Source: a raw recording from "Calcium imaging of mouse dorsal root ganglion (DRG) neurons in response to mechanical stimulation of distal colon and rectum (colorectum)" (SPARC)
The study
Mouse colorectum, spinal nerves and DRGs from T12 to S1 were removed together and kept in warm Krebs solution. The collection was made to characterise how colorectal sensory neurons respond to mechanical stimuli and to acidic hypertonic and inflammatory solutions, and where their cell bodies lie.

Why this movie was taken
It is one routine recording of many, not chosen for what it shows. It films the L6 ganglion of mouse 20200930 (saline group), still connected to the colorectum. VGLUT2 sensory neurons express GCaMP6f, brighter when calcium rises. The stimulus, read from the file name, is graded distension (steps from 15 to 60 mmHg); onset times are not recorded. 'Lyr1' probably means one focal layer. Only a small share of a ganglion's neurons serve the colon. Left: widefield fluorescence, reduced in size. Right: the same field, aligned, showing each spot's rise over baseline relative to its surroundings (black none, white 7%), lightly smoothed. The right panel hides field-wide changes; movement, focus shifts or debris can also light it up, and rings or crescents are probably dust. 175 frames, one in 7 of 1225, so brief events may be missed. No time stamps or scale; complete recordings of this series last about 30 to 35 s.

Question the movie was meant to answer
Do any neurons in this ganglion change their calcium signal during colorectal distension, and if so which, when and for how long?

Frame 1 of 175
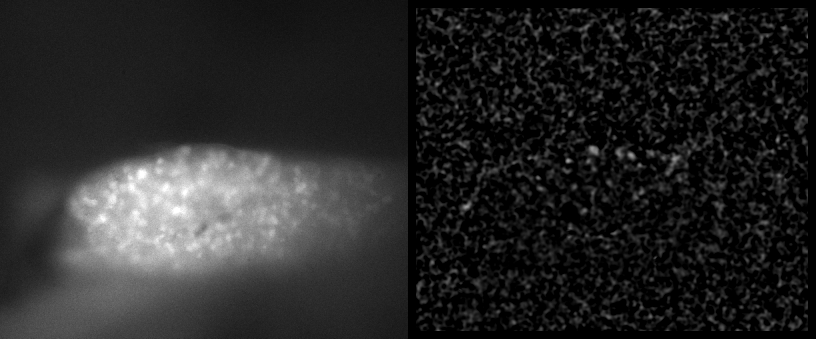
This L6 ganglion packs together the cell bodies of sensory neurons, each with one axon that splits at a T-junction into a peripheral branch and a central branch toward the spinal cord. A few of the peripheral branches reach the colorectum, at this level mainly through the pelvic nerve. Known from other work, stretch of the gut wall opens mechanosensitive channels in the endings. Spikes then travel up the axon and invade the soma, where voltage-gated calcium channels open and GCaMP6f brightens. The soma signal therefore reports firing that began in the distant gut. Graded distension should recruit low-threshold afferents first and high-threshold ones at higher, noxious pressures, while neurons serving skin, muscle or other organs should stay silent. In L6, fewer than a tenth of the neurons serve the colorectum [PMC6513768].

The ganglion now looks mostly at rest. Many VGLUT2 somata glow steadily as rounded bodies, but that glow mixes indicator expression with resting calcium, so a bright cell is not necessarily a firing one. In the rise map, a few soma-sized spots along the ganglion's upper margin, reaching toward its tapered end, and one at its blunt end stand slightly above the noise. They could be weak ongoing activity, or tissue not quite in its baseline state, as the faint line along the ganglion's edge suggests. Nothing yet ties them to distension.

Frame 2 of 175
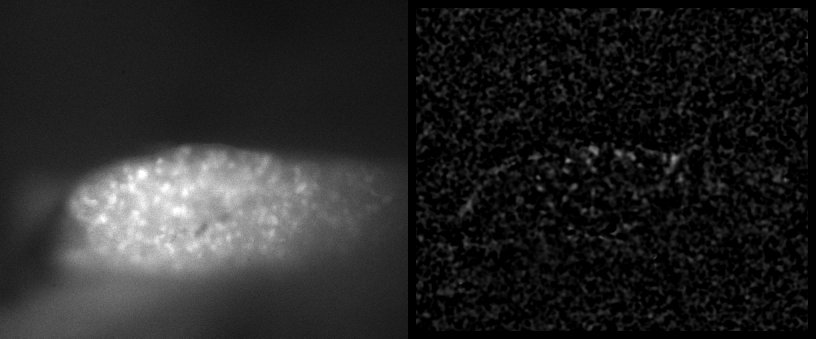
No neuron has clearly begun a new response. About 0.2 s has probably passed, judging from the usual length of these recordings. The somata keep the same pattern of resting glow, and the few spots near the upper margin stay slightly raised in the same places, so they are not random noise. That persistence alone does not show firing: GCaMP6f and somatic calcium both take longer than this to decay after a burst, and a small difference of the tissue from its baseline state would hold just as steady.

The spot at the blunt end now reads as a streak along the border, and the outline is still faintly traced, especially at the upper margin. The very first frame is noisier than the rest, so the streak may only have become clearer rather than changed. Neurons do not line up along an edge this way, so slight displacement or refocusing of the ganglion probably explains this part of the signal, and weak activity in that end spot looks less likely.

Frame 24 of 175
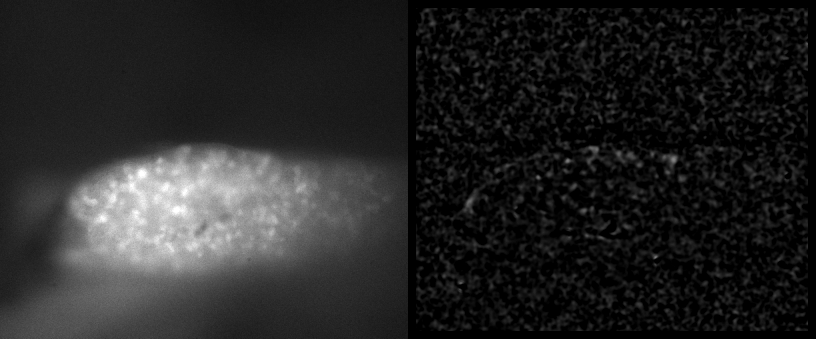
No neuron starts a distension response over these roughly 4 s. The somata keep their resting pattern, and no cell shows the sharp rise and slower decay that a burst of invading spikes would produce in GCaMP6f. In recordings of this ganglion at three other focal layers, a first sustained tug on the tissue begins a little over 1 s in, presumably with the lowest pressure step. Here the ganglion keeps its place to within a small fraction of a soma's width, so either that step has not yet reached the gut in this run or it pulls too weakly to move the ganglion. Colonic afferents could also be below threshold, or lie deeper and out of focus.

The soma-sized spots inside the ganglion and near its upper margin stay in place, and several grow a little fainter together. Separate neurons ending their activity would be expected to decline at different times, so a shared cause is more likely: probably slow settling of the tissue, or indicator bleaching that affects bright somata more than the surrounding haze. Low ongoing firing in one or two of them cannot be excluded. The ganglion's border still flickers in the rise map without trend, as tiny alignment errors at a steep edge would make it do.

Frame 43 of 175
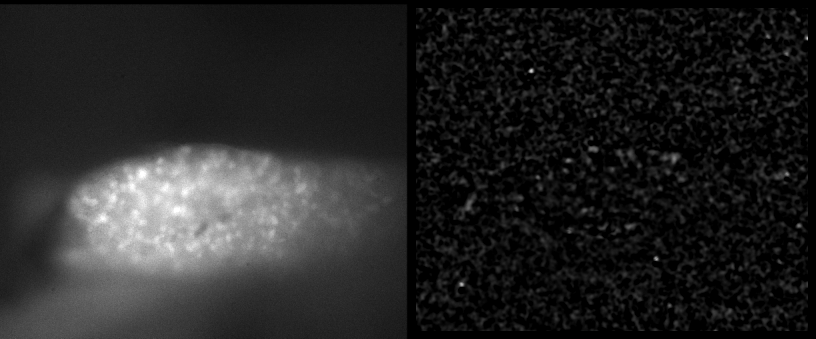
The ganglion is pulled out of place, but still no neuron shows a distension response over these 3 to 4 s. Almost at once it shifts by roughly half a soma's width, in about 0.3 s, and holds there for some 2.5 s. It then slips most of the way back for about half a second before being pulled again, a little further. Sharp points mark both shifts, mostly outside the ganglion where there are no somata. They are smaller than a cell body and come and go together, as specks fixed in the camera or optics would when the image is realigned to moving tissue.

Two held pulls with a short release resemble the stepped tugs seen in other focal layers of this ganglion, where the second begins within half a second of the one here, although the first starts and ends earlier there. The colorectum filling and pulling on its nerves is therefore a likely cause, though bath flow or drift is not excluded for the first shift.

The same few soma-sized spots near the upper margin stay weakly raised through both shifts, with no abrupt rise or decay, so sideways movement is not their main cause. A slow change in focus or bleaching suits them better, though slow tonic firing in one or two remains possible. The rest of the VGLUT2 somata keep their resting glow.

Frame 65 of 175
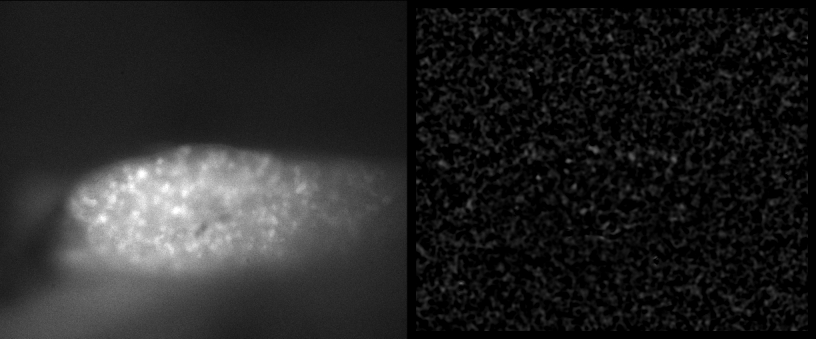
The ganglion is held displaced for about 4 s and then released, while no neuron begins a distension response. Its position barely changes until the last 0.2 s, when it slips back toward its starting place and the sharp specks outside it, steady until just before, vanish together. That supports reading them as fixed specks. In three other focal layers of this ganglion the second tug lets go at the same moment. A shared moment points to the timed distension protocol rather than chance handling, so this hold was probably the second pressure step, nominally 30 mmHg, and its release.

The VGLUT2 somata hold their resting glow, and no cell body shows the abrupt rise and slower decay expected when a volley of spikes invades it. If the pressure did reach the gut, the silence means that no colonic afferent in this focal plane responded visibly, though the pressure itself is not recorded. A few soma-sized spots near the upper margin dim but persist through the release, so a simple sideways offset does not explain them. A slight focus difference could, and weak tonic firing remains possible, though nothing links it to the stimulus.

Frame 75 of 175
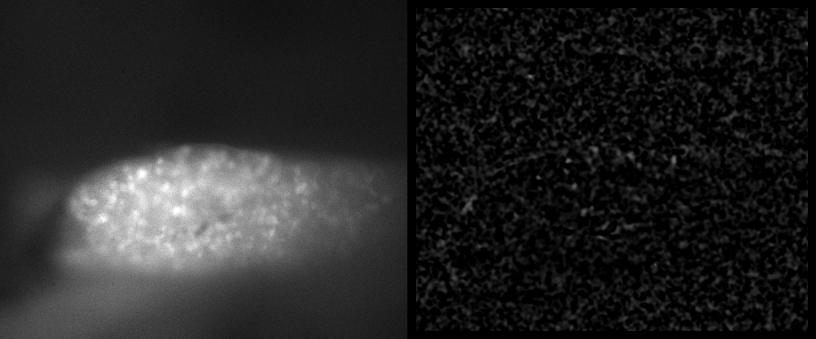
The ganglion rests in its released position, and no neuron begins a distension response over these 2 s or so. The VGLUT2 somata keep their resting glow, and the few weakly raised ones below the upper margin flicker without a sustained climb. Conduction delay is unlikely to explain the silence: even slow unmyelinated afferents, at roughly half a metre per second in other work, would carry spikes over a few centimetres from the gut in about a tenth of a second. Any colonic afferents in view are therefore more likely unstimulated, below threshold or out of focus. Other focal layers of this ganglion are at rest between tugs for most of the same period, and their third tug begins only near its end. No such pull is visible here yet.

The upper border lights up as a thin line and then wavers, while a streak persists at the blunt end. Somata firing together would not trace a continuous edge, and the specks fixed in the optics show that the ganglion has not moved by more than a small fraction of a soma. Tiny alignment errors at a steep edge explain the border better than a new movement.

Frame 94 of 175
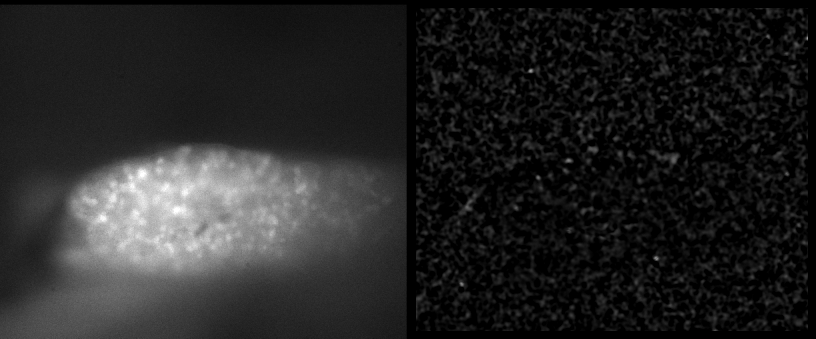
No neuron begins a distension response over these 3 to 4 s, and the VGLUT2 somata keep their resting glow. The most persistent raised spot, a soma-sized one below the upper margin toward the tapered end, flickers and finally looks broader, but it never makes the clear climb and slower decay that a volley of spikes would leave in GCaMP6f.

The clear event is mechanical. The ganglion stays still until roughly the last 0.3 s, then shifts abruptly in the camera's view, by more than half a soma's width: sharp points reappear together, mostly outside it, as they did earlier. One lies just beside a small dark speck near the lower margin, as expected if dirt fixed in the optics is displaced when the image is realigned to the tissue. In other focal layers of this ganglion a third tug holds through the whole of this period, so this pull comes late. The pressure may have reached the gut late in this run, or slack in the nerve may have delayed the pull, but a separate tug or bath flow is also possible. No soma lights up with it, so it is not evidence of afferent firing. The weakly raised spots survive the jump, so sideways movement alone still explains them poorly.

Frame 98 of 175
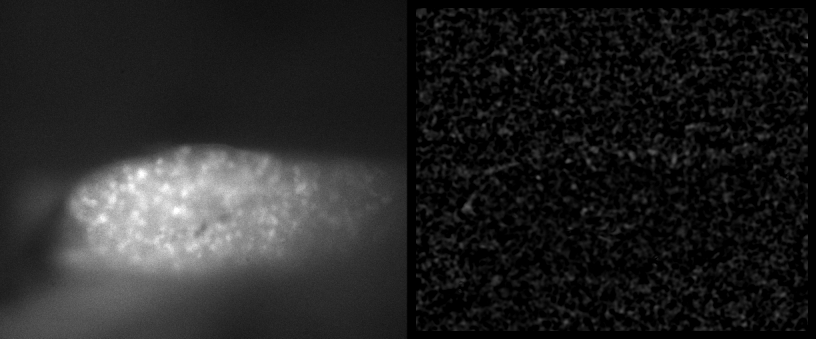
No neuron begins a distension response over this interval of roughly 0.8 s. Instead the ganglion slips back toward its earlier position. The sharp points outside it hold for most of the interval, weaken together and are gone by the end, while faint streaks return along the upper border and blunt end. The displacement therefore lasted just under a second, more like a brief tug and release than slow drift. In other focal layers the third tug lets go at this same moment. A shared release points to the end of the third pressure step, nominally 45 mmHg, even though the pull appeared late here. It does not prove that pressure reached the gut normally in this run.

The broad soma-sized spot toward the tapered end fades over the same moments and breaks into short streaks in line with the border, and several neighbours dim too. Its brightness has wavered by as much while the ganglion was still, so neither the movement nor a calcium decay is needed to explain this fading. A firing neuron's GCaMP6f signal would keep the shape of its soma as it decayed.

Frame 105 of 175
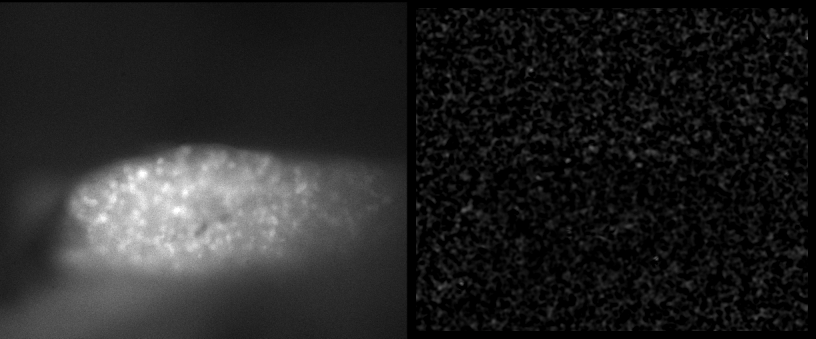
No neuron begins a distension response over these 1.3 s or so. The VGLUT2 somata keep their resting glow, and none shows the abrupt rise and slower decay of a spike volley.

For most of the interval the ganglion rests, matching the pause between tugs in other focal layers; the streak along its upper border breaks up without any real change of position. In the last 0.2 s it shifts again. A few sharp points return, some well outside the ganglion, as the blunt-end streak weakens and the weak spot toward the tapered end comes close to the noise. The fourth and strongest tug begins at the same moment in three other layers. Pressure rising in the colorectum, nominally to 60 mmHg, is therefore the likeliest cause of this pull, although the pressure itself is not recorded. Any high-threshold afferent in focus should be recruited from here on, if it is recruited at all.

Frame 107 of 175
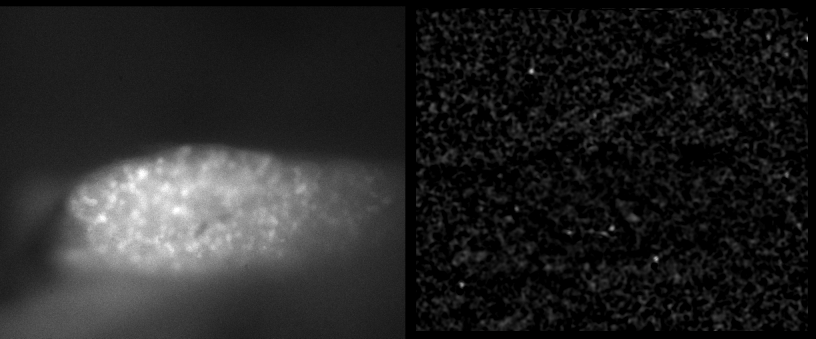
No neuron shows a convincing distension response over these 0.4 s or so; the ganglion itself moves. The pull that has just begun carries it to its largest displacement so far, about a soma's width, mostly in the first half of the interval. The blank margin left by realignment widens at the top, and sharp points strengthen together in the tissue and well outside it, where there are no somata. The blunt-end streak disappears, and the somata begin to look softer, so the ganglion is also leaving its focal plane.

Inside the ganglion, a point and a short streak brighten beside a small dark mark. This mark travels with the tissue, unlike the fixed specks, so it probably lies on or above the ganglion, and it loses contrast as focus changes, letting nearby light spread into it. A faint, broader, soma-sized patch also appears near a second, blurred dark mark. A weakly activated neuron could look like this, but its timing and place fit a blurred shadow better. Calcium in a firing soma should decay in place after the stimulus ends.

The same pull begins at this moment in other focal layers, which points to the highest distension step.

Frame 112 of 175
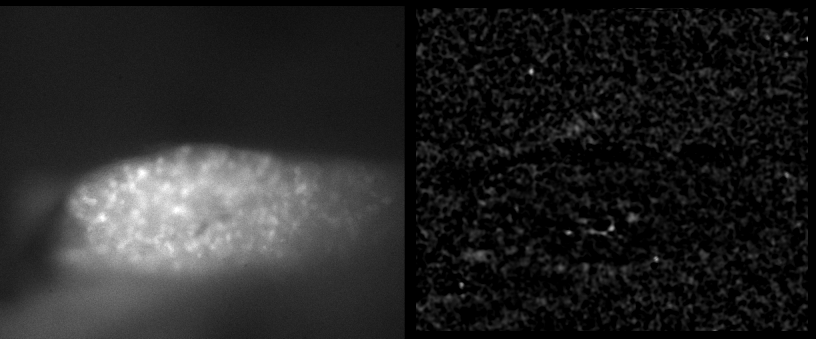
No neuron begins a convincing distension response over these 0.9 s or so; the ganglion stays displaced. The sharp points outside it mostly hold, so the pull is sustained, unlike the brief tug before it and more like the earlier holds of several seconds. The upper border turns darker while faint patches strengthen along the lower margin and the somata keep softening, as if the tissue has tilted or changed focus rather than only slid sideways. Somata excited by afferent spikes would not follow opposite edges in this way.

Beside the small dark mark, the streak gains short arms that partly outline it, which fits a shadow losing contrast better than a rounded soma. The soma-sized patch near the blurred mark strengthens somewhat, in step with that streak. A weak response there is not yet excluded.

A faint patch just outside the upper border drifts toward the blunt end. A soma cannot travel like this, so it is probably floating debris or stray light. It shows that something is moving in the bath, but it drifts while the ganglion holds still, so the pull on the ganglion is more likely passed on through its nerve.

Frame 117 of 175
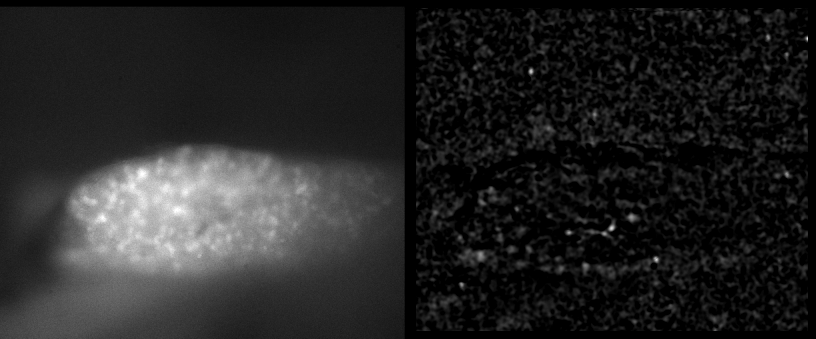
No neuron starts a convincing distension response over these 0.9 s or so; the ganglion stays displaced and softens a little further. The sharp points outside it persist, as expected of a held pressure step.

Several soma-sized patches rise gradually along the lower margin and near the blunt end, while the upper border darkens further and a thin line forms just inside it. If these were colonic neurons crossing threshold, they should be few and scattered, each rising on its own schedule. A shared rise at the margins, opposite a darkening edge, fits tilt or refocusing better. The low patch near the blunt end also brightens during this same pull in other focal layers, where different somata are in focus, which further favours a mechanical cause.

Near the end the whole field dims by about 1 to 2%, bath as well as ganglion. A shadow or flicker of the illumination would do this, whereas a fall in neuronal calcium could not darken the bath. The patch beside the blurred mark still neither climbs sharply nor decays. The faint patch outside the upper border keeps moving toward the blunt end as it spreads and dims, which further supports drifting material or stray light.

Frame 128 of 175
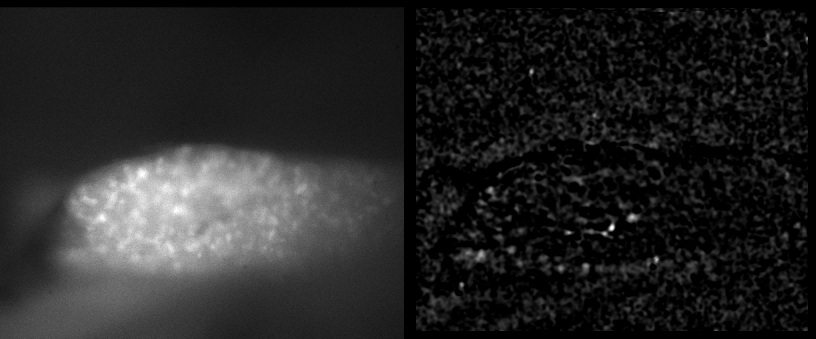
No neuron starts a convincing distension response over these 2 s or so. The ganglion stays displaced, since the sharp points outside it persist, and it drifts a little further out of focus. The field-wide dimming lifts within about a second. The somata look softest by the end, while the rise map fills with thin curved lines around dark, soma-sized gaps. Blurring would do this by spreading each cell's light into the spaces between cells, whereas firing should brighten the bodies themselves.

Two candidates stand out. A soma-sized spot just inside the upper border near the blunt end strengthens over the first 0.7 s or so, then holds. A colonic afferent firing steadily under sustained pressure could plateau like this, but so could a cell brought into focus. The patch beside the blurred mark dips and then climbs to its brightest by the end. Late recruitment of a high-threshold afferent could look like that, but the streak beside the small dark mark, which is not a soma, climbs with it, so a shared loss of focus explains both more simply. The lower-margin patches rise little further, which weakens the case for building activity there. Whether any of these fades when the pull ends should help.

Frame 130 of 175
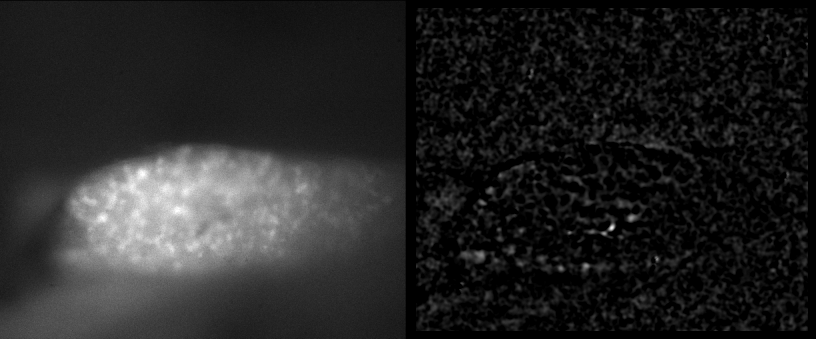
No neuron starts a distension response over these 0.4 s or so; instead the ganglion is released, almost all in the second half. The blank margin left by realignment at the top nearly disappears, and the sharp points outside the ganglion weaken together after a displacement of about 5 s. The fourth tug lets go at the same moment in three other focal layers, and 5 s is the length of one distension step in this laboratory's published protocol [PMC6513768], so this is probably the end of the highest step. The tissue is almost back in place, but not back in focus: the streak outlining the small dark mark remains, and the upper border lights up again toward the tapered end.

This begins the test set for the candidates. The soma-sized spot near the blunt end and the patch beside the blurred mark both dim in step with the fixed points, within about 0.2 s. Somatic calcium after sustained firing usually clears more slowly, and since the pressure and the movement end together, the speed of the fall matters more than its timing. Movement with refocusing therefore explains both better. The lower-margin patches fade less and still need following.

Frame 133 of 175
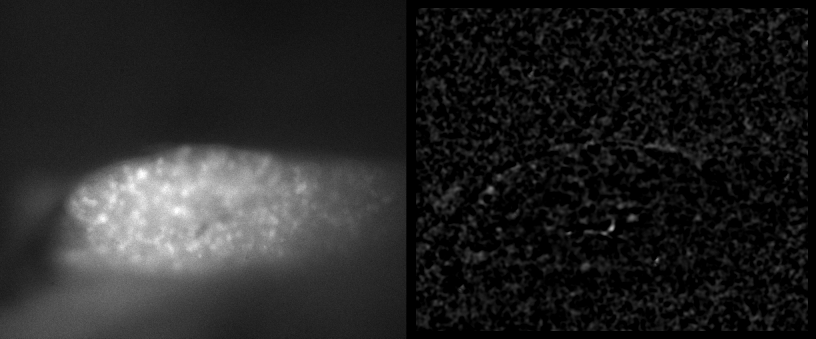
No neuron starts a distension response over these 0.6 s or so; the ganglion recoils past its starting position by about a quarter of a soma and regains only a little of its sharpness. The lower-margin patches, left as candidates, fade together by roughly a third to a half, fastest at first, but most stay faintly above the noise. At the same time the dark band outside the upper border fills in and the thin lines between somata weaken. GCaMP6f could perhaps decay nearly this fast after a short burst, so speed alone does not decide it, but firing neurons would not fade in step with the opposite border. Partial reversal of the tilt or refocusing explains these patches better, and the lasting remainder fits tissue that has come to rest in a new focal position.

The streak beside the small dark mark weakens but persists. The patch near the blurred mark dims further but also remains. The soma-sized spot near the blunt end, which dimmed earlier, recovers slightly. It lies in line with the returning border streak, so the altered focus is the likely cause, though weak firing there is not excluded.

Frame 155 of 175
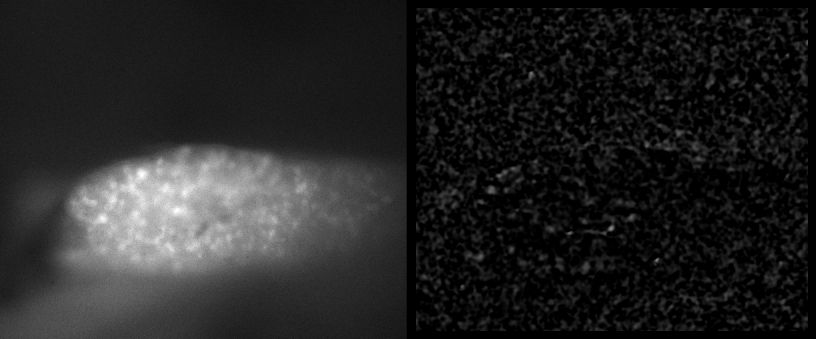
No neuron begins a distension response over these 4 s or so, and the VGLUT2 somata keep their resting glow. After its recoil the ganglion settles close to, but slightly beyond, its original position and stays softer than before the last pull. A point well outside the tissue shows weakly, as this small lasting offset would make it do. The stillness suits a gut no longer being distended. Afferents that keep firing after the stimulus would be easiest to notice now, and none appears.

About two thirds of the way through, the whole field dims abruptly for under half a second, by 4 to 5% in the bath and about 2% over the ganglion, and then recovers to a level 1 to 2% lower. Bath that dims more than the neurons points to the illumination or something in the light path, not to calcium.

The streak along the upper border comes and goes, as small alignment errors at a steep edge would make it do, and the soma-sized spot near the blunt end wavers without a net trend. The patch beside the blurred mark fades slightly at first and then holds, as does the streak outlining the small dark mark. A calcium decay would continue toward baseline, so the altered focus explains them better.

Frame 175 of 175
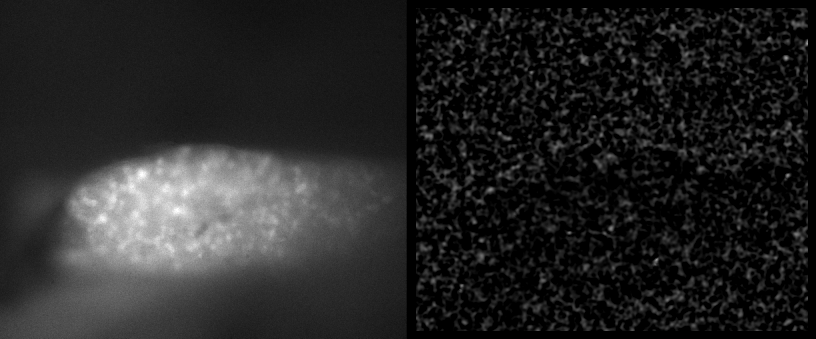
No neuron begins a distension response in these last 4 s or so, and the VGLUT2 somata end with their resting glow, a little softer than at the start. The ganglion holds its position. The soma-sized spot near the blunt end flickers beside the border streak, and the patch beside the blurred mark wavers around the same weakly raised level, together with the streak beside the small dark mark. Calcium left from an earlier burst should have cleared by now, so these lasting differences fit a ganglion that has come to rest at a new focus. In the last frame the noise rises everywhere, as it did in the first; this comes from the smoothing at the ends of the recording, not from the neurons.

For the movie's question, no neuron here shows a convincing response to attribute to distension. L6 does supply the colorectum, and in another focal layer of this ganglion one soma brightens with the third and fourth tugs and fades within about 2 s of each release, as a high-threshold colonic afferent would. Responsive cells may therefore lie outside this focal plane. Brief or weak responses could also be lost between the sampled frames or beneath the movement and blur, and without a pressure trace the silence cannot be matched firmly to a pressure.

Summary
Stretch of the colorectum should open mechanosensitive channels in afferent endings. Spikes then reach the L6 ganglion within a fraction of a second, and calcium entering the invaded somata brightens GCaMP6f. Taking about 0.2 s per sampled frame, the VGLUT2 somata keep their resting glow throughout the 30 to 35 s, and none shows a convincing sharp rise and slower decay. A few soma-sized spots near the upper margin are weakly raised at first, decline slowly, and disappear only when the ganglion loses focus at about 21 to 22 s.

The main events are mechanical. The ganglion is displaced four times: at about 5 to 7.5 s, 8 to 13 s, 18.5 to 19.5 s and 21 to 26 s, by roughly half to one soma's width, most in the last. The last pull also tilts or defocuses it, as somata soften, the upper border darkens and lower-margin patches rise (frame 128). These patches only partly fade on release (frames 130 to 133). The ganglion recoils slightly past its start and regains little sharpness, which probably explains the weak spots that last to the end. The whole field, bath included, dims briefly at about 23 s and again near 29.5 s, so these dips are optical.

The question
No neuron in view shows a convincing calcium response to distension, so there is no cell, onset or duration to report. The stimulus can be dated only indirectly. In three other focal layers of this ganglion, four tugs of about 5 s grow in size step by step, as expected of 15, 30, 45 and 60 mmHg steps. Here the releases at frames 64, 97 and 129 and the onset at 105 match theirs, the second pull begins within half a second of theirs, and the first and third begin late. Distension therefore probably did occur, but its pressure in this run is not recorded.

The movie argues against large, sustained responses in the focused somata. Artificial rises of about 8% of local brightness, added to the same images, were mostly recovered, whereas rises of 5% were often missed and smaller ones nearly always. It cannot show that the ganglion lacks responding colonic neurons: in one of those other layers a soma brightens with the third and fourth tugs only, like a high-threshold afferent. Frames 1, 65 and 105 show unchanged resting somata. Frame 128 holds the strongest candidates, but they dim with the release (frames 130 to 133), and those that linger hold a weak, wavering level without decay (frames 155 to 175).

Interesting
1. The ganglion's movements share several onsets and releases with those in other layers. Distension pulling on it through the nerve is therefore the likeliest cause, though the late first and third pulls are unexplained; pressure arriving late or slack in the nerve is a guess. Recording pressure and filming the gut together, then repeating with the nerve slackened or gut muscle relaxed, would test this.

2. The somata stay quiet even while the ganglion is displaced. If its nerve is being pulled, that strain was too weak to excite the somata in view visibly. Confidence is low, because defocus could hide small responses. Controlled pulling with refocusing, followed by nerve stimulation or high potassium to confirm that the cells can respond, would test it.

3. Neighbouring somata differ in resting glow, and these differences persist. They could reflect indicator expression, resting calcium or depth. The pattern is clear, but its cause is unknown. Optical sections, a calcium-independent reference label and calibration with ionomycin and calcium chelation would separate these.

